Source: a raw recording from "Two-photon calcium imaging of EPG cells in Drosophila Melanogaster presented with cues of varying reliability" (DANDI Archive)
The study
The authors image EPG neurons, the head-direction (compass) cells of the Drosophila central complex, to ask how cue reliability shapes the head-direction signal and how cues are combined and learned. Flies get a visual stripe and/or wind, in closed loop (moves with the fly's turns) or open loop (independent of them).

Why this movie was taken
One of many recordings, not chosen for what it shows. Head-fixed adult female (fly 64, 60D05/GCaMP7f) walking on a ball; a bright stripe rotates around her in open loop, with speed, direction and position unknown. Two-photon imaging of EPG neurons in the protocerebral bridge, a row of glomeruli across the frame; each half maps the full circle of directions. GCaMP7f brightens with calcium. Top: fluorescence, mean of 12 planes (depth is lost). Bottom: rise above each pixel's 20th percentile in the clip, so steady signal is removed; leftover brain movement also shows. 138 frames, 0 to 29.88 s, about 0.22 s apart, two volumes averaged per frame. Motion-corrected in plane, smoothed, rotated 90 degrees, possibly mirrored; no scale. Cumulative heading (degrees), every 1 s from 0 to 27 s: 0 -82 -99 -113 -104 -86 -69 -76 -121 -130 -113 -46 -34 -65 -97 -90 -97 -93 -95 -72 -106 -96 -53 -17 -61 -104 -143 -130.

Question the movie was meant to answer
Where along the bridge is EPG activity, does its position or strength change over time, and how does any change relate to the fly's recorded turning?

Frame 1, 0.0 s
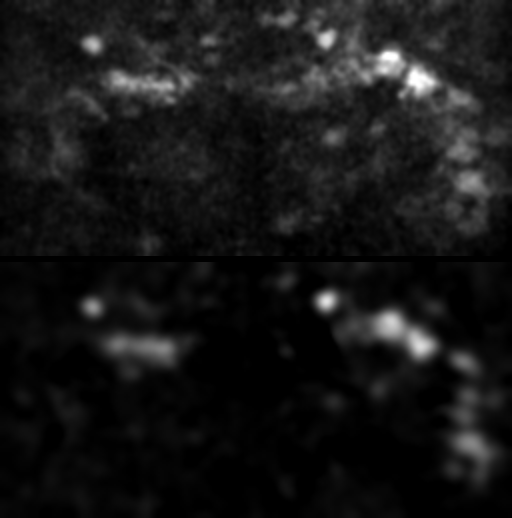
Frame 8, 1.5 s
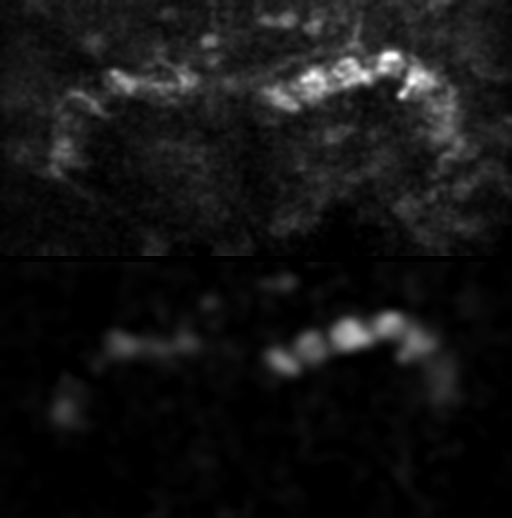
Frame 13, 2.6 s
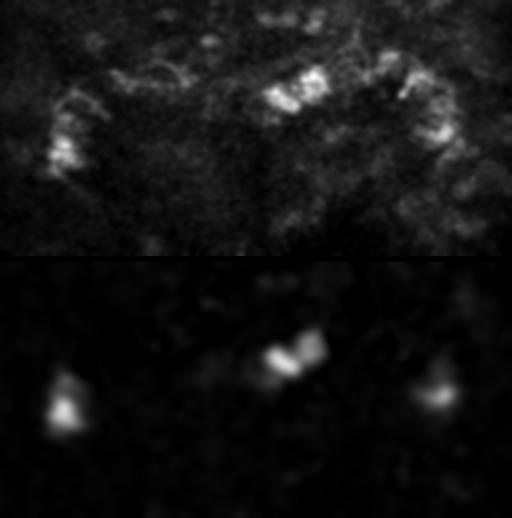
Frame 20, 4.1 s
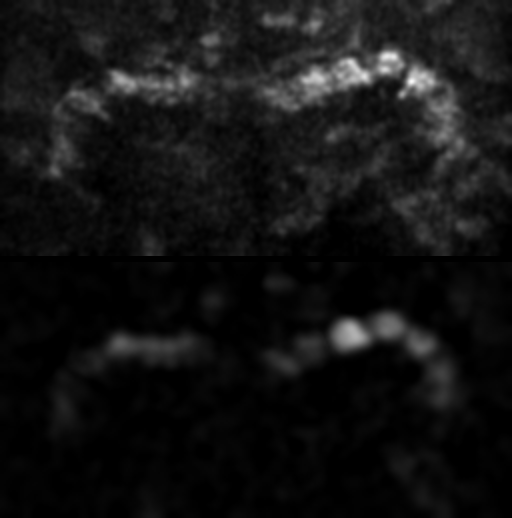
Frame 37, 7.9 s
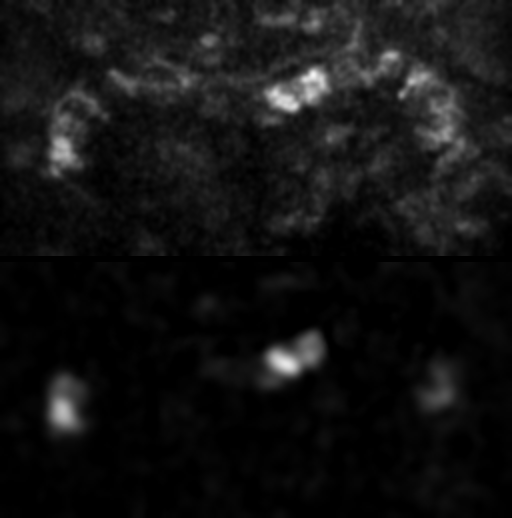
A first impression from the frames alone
One sector of the ring is nearly skipped, and the gap appears in both copies of the map. Seen: the bump dwells in the brighter half's first and second or third to fifth glomeruli. The sixth and seventh clearly lead only around 24.4-25.1 s, and the medial glomeruli of the dimmer half stay almost dark except for faint spots at about 13.1 and 24.6-25.1 s. Known: in EPG anatomy, outer glomeruli on one side share directions with medial glomeruli on the other. Inference: the same directions are weak at two separate tissue sites, so one patch of poor expression or optics is an incomplete explanation. Visual drive may be uneven around the ring, or the stripe may be out of view, jumping or fast over that sector. In that case the compass would have an attracting and a repelling sector under visual drive.

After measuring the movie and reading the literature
Compass signal often swings back instead of circling
While a light bar was said to circle this fly, her internal compass signal failed to complete the circle in 3 of 5 cycles and seldom visited one part of its ring, but that part was used heavily in another recording of the same fly, so it does not look permanently weak.

The stripe's position is not in the file, so the test that would explain this gap, bump phase against stripe phase, could not be run. What follows separates what is seen from what is inferred.

Seen: the EPG bump alternates between two neighbouring blocks of glomeruli with a 5.72 s period (R2 0.93), near the published 60 deg/s speed. Of five cycles, 2 complete a turn (321 and 355 degrees) and 3 do not (-50, 25, 22). The first cycle's direction is undecodable because the population vector nearly vanishes, and the right half alone gives 0.84 net turns against 2.02 from the left. The reader's gap is real: the weak 135 degrees holds 7.5 % of frames, and the outer glomeruli lead in about 3 %, chiefly at 24.4-25.5 s. A second sparse bin (3.7 %) lies between the favoured blocks. The gap appears in both halves (gain-normalised r=0.77; unnormalised 0.40), but the dim half's medial glomeruli have low gain, which exaggerates their darkness.

In the same fly's rec_15982070 (period 1.94 s), the supposedly skipped outer segments lead in 68 and 56 % of frames in the first two quarters, then 6 and 24 %. A permanent weak sector is therefore unlikely, on one comparison recording. What repeats is incomplete turning: 4 of 14 cycles complete there, 8-9 of 14 in fly 63 and 2-3 of 14 in fly 66. Fly 30 circles in 7 of 7 (left half) or 5 of 7 (right). The fast movies have only about nine frames per cycle, so those counts are less secure.

Heading oscillates at the same period and correlates with the swing (r up to 0.77, bump leading), so steering remains a rival. The residual correlation is -0.04, but on 26 samples. The swing persists in the second recording, where she makes only small turns.

Inferred: I favour incomplete following, in which the stripe pulls the bump forward, loses it, and pulls it back. Speed alone does not explain it, since the slowest movie also fails. Simple simulations are split: this movie's gap looks like pull from the front only, while the second recording looks like uniform pull. The reader's idea of uneven visual drive stays open; the idea of a fixed attracting and repelling sector does not fit.

The source text describes open-loop stripes at 30-200 deg/s but not this behaviour in what I read; Extended Data Fig. 7 was unavailable. The nearest paper opened, a ring-attractor model (PMC11365315), predicts lost following and oscillation when a cue moves too fast. What is left as new is a descriptive fly example, not a mechanism.

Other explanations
1. Uneven visual drive around the fly (the reader's milder version). This is one form of the main explanation and about half of its 65 %. For: the main movie's gap resembles the frontal-pull simulation; one top-row panel was removed on the fly's right. Against: a 360-degree panorama, pooled phase crosses the gap in two cycles, and the second recording fits uniform pull better. The neglected glomeruli also change, which would need a changed bump-cue offset. Untestable without the stripe trace.

2. The fly's own turning sets the bump's range, about 15 %. For: heading oscillates at the same period (best 5.70 s, R2 0.58, amplitude 33 deg), r=0.64 at zero lag and 0.77 with the bump leading by 0.5 s. Against: the bump leads (weak evidence in a periodic signal sampled at 1 s); residual correlation -0.04, from only 26 samples and after removing most shared variance, so low power; in rec_15982070 turning is small (R2 0.04 at the stripe period) yet the bump still swings.

3. The stripe itself oscillated or jumped, about 10 %. The record and Methods say rotating; the file does not settle it.

4. Poor expression or optics as the full cause, about 5 %. The same tissue lights up in rec_15982070. It does explain part of the dimness of the dim half's medial glomeruli.

5. A fixed attracting and repelling sector of the ring (the reader's strong version), about 5 %. Contradicted by 1 of 1 other recording of this fly.

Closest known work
Nearest: PMC11365315 (passages opened), a ring-attractor model that, when an external cue moves too fast while a self-motion shift is also present, stops following and oscillates between the two signals. Same: failure to follow a moving cue gives repeated switching. Differs: model only, no skipped sector in flies, and its speed threshold is not supported here, since the slowest of five open-loop movies also fails. Left as new: a descriptive fly example of period-locked, incomplete rotation with a sector that is neglected for a time.

PMC5328262 (passages opened): a model of the Seelig and Jayaraman data, in which a 270-degree arena with an instantaneous jump at the rear maps onto the full ring. Differs: here the arena is 360 degrees and the bump often swings back.

PMC5440168 (passages opened): states that cue jumps can reset the bump. PMC11446847 (passages opened): ER4d receptive fields cover the visual field as a population, which argues against a total blind sector. PMC12724720 (passages opened): learned bump-cue offset. Seelig and Jayaraman 2015 and Fisher et al. 2019 are likely relevant, but the ids I tried could not be opened, so the novelty search is incomplete.

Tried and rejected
Saturation is 0.14 % of pixels and no frames are duplicated. Frame-1 movement was excluded. A tissue-fixed gap was rejected with the same fly's second recording. Heading as the direct driver is not supported but not excluded. The Fourier phase pooled across both halves gave -6.96 net turns for rec_15982070 against -3.9 from segments, so its cycle counts are method-dependent; the separate halves gave -4.0 and -3.8. In other flies the halves differ by up to two cycles.

Could processing have produced it? Measurements used the top panel, so the bottom panel's baseline subtraction is not responsible. Averaging 12 planes can mix depths and lower gain in some glomeruli but cannot make the same tissue light up in one recording and not another. At 0.22 s per frame the main movie has about 26 frames per cycle, so direction is well sampled there. The 1.94 s movies have about 9, so fast sweeps may be blurred by averaging and calcium decay, and those cycle counts are less secure. Only 30 s, five cycles, were seen of a protocol described as 60-s blocks, so a gap lasting a few cycles may be chance.

